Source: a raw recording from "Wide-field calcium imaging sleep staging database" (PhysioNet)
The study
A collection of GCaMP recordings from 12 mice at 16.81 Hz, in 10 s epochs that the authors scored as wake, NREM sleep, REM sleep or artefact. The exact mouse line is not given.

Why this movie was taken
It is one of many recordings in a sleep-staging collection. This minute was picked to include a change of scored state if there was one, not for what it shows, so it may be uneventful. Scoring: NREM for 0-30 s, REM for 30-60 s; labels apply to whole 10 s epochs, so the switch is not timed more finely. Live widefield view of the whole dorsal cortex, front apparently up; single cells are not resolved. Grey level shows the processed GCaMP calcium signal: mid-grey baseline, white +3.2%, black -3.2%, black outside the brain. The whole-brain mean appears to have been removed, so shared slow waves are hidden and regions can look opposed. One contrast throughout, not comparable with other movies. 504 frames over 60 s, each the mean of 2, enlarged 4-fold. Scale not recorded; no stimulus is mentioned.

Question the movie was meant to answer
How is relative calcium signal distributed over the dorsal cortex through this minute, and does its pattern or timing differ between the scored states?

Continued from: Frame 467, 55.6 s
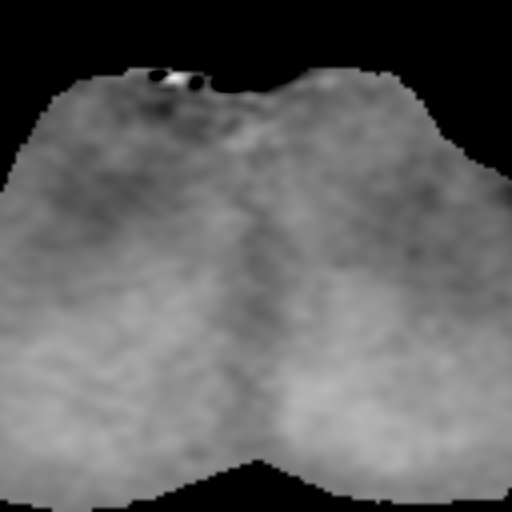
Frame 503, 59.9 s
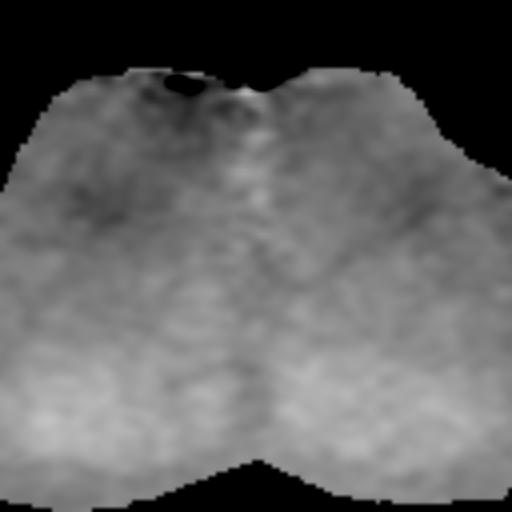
The cortex ends the minute in a second, stronger posterior-dominant phase of scored REM. Visual cortex stays about 0.6-1.0% above the mean on both sides from 55.6 to 59.9 s, with retrosplenial cortex similarly raised in one hemisphere, while the relative excess in central cortex weakens. The anterior low deepens and widens: anterior-lateral, probably motor-somatosensory, cortex reaches about -0.9 to -1.1%, and frontal, probably motor, cortex in front of it sinks steadily, to about -1.2% in one hemisphere and -0.7% in the other. Sustained drive to visual and retrosplenial circuits, perhaps cholinergic or thalamic, with motor cortex suppressed, could explain this; motor suppression in REM is reported in other mice [PMC9653484]. Mean subtraction may deepen the anterior lows.

Central-medial cortex varies faster: it is modestly active on both sides at 57.0 s, then mainly in one hemisphere at 58.4-59.2 s, and near the mean by 59.9 s. The narrow midline low fades centrally but remains posteriorly, while irregular anterior-midline brightening is probably vascular or motion-related.

Across the minute, visual cortex was mostly below the mean in NREM and mostly at or above it in REM, but the patterns overlap, and the shift began before the scored boundary. One transition cannot establish a REM signature.

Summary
The sleeping mouse's cortex works as linked bilateral networks whose relative activity keeps shifting. GCaMP pools calcium from many neurons per area; thalamic, callosal and neuromodulatory inputs probably set the balance. In early NREM (0-25 s) visual cortex was mostly below the brain-wide mean, strongest near 1.8 s and weakening to near-balance at 13.1 and 18.3-18.7 s, while anterior-lateral, probably motor-somatosensory, cortex stood above it. From about 25 s central-lateral, probably somatosensory, cortex sank on both sides, lowest near 27.7 s, and at about 27 s posterior visual and retrosplenial cortex rose. This weakened by 29.6 s without disappearing, crossed the scored boundary and dominated REM to about 40 s. It lapsed by 42.7 s; retrosplenial cortex then fell while frontal and lateral areas rose. Between 54.5 and 54.9 s the balance flipped abruptly to the strongest sustained posterior phase of the minute, with anterior deficits that deepened to the end. Shared up and down states would be hidden by mean removal.

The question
Partly answered. Regional signal is broadly bilateral, with opposition mainly between anterior-lateral or somatosensory and posterior cortex. In its two hemispheres visual cortex was below the mean in 90% and 83% of NREM frames, but in only 13% and 37% of REM frames. The states overlap: the posterior-dominant pattern began in scored NREM, and 42-54 s, scored REM, is frontal-and-lateral. Timing gives no clear separation: both states show slow drifts over seconds with changes within 0.2 s riding on them. Regional fluctuation at 0.5-4 Hz fell only gradually, from about 0.12% to 0.10%, with no step at 30 s.

Comparison recordings limit generality. Another mouse scored NREM then REM (Ms12) also turned from anterior-lateral to posterior dominance, but several seconds after the scored switch, and its 0.5-4 Hz fluctuation fell by about a third. A third (Ms6) was posterior-dominant in NREM already, with a surge late in REM. Another recording of this mouse (Ms8_fc5) kept one posterior-dominant pattern through REM and the following NREM, reversing only later in wake. In work on other mice, visual and retrosplenial cortex are more active in REM, motor cortex is suppressed and somatosensory cortex is more active in NREM [PMC9653484]. The unknown per-area baseline, 10 s scoring and mean removal prevent any statement about absolute activity.

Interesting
1. Posterior cortex rose and somatosensory cortex fell about three to five seconds before the epoch scored REM. Regional drive may change before the whole brain switches, as REM-like patterns become more frequent in the 20 s before REM in other mice [PMC9653484]; alternatively, REM had already begun inside the last NREM epoch. Moderately sure of the pattern, unsure it predicts REM. Test: align many transitions to simultaneous EEG/EMG, against matched NREM periods, keeping the global signal.

2. REM was not one pattern: a posterior phase, about twelve seconds of frontal-and-lateral balance, then a flip within about 0.4 s to a stronger posterior phase. Late-REM posterior surges also appear in Ms12 and Ms6. These may be tonic and phasic substates. Moderately sure of the surges, low confidence in the cause, because facial movement and pontine waves were not recorded here. Test: align surges to twitches, pontine waves and hippocampal theta.

3. Frontal cortex of one hemisphere was repeatedly low (10.6, 16.9, 24-25, 30-39 s), twice with a lateral visual deficit in the other hemisphere, but at 38.9 s that visual cortex was active, so the diagonal pairing is not fixed. The same frontal spot also stands apart from its surroundings in Ms8_fc5, with opposite sign, so a lasting local or optical difference is possible. Low confidence. Test: cluster patterns across the recordings, compare with shuffled data and vessel maps.

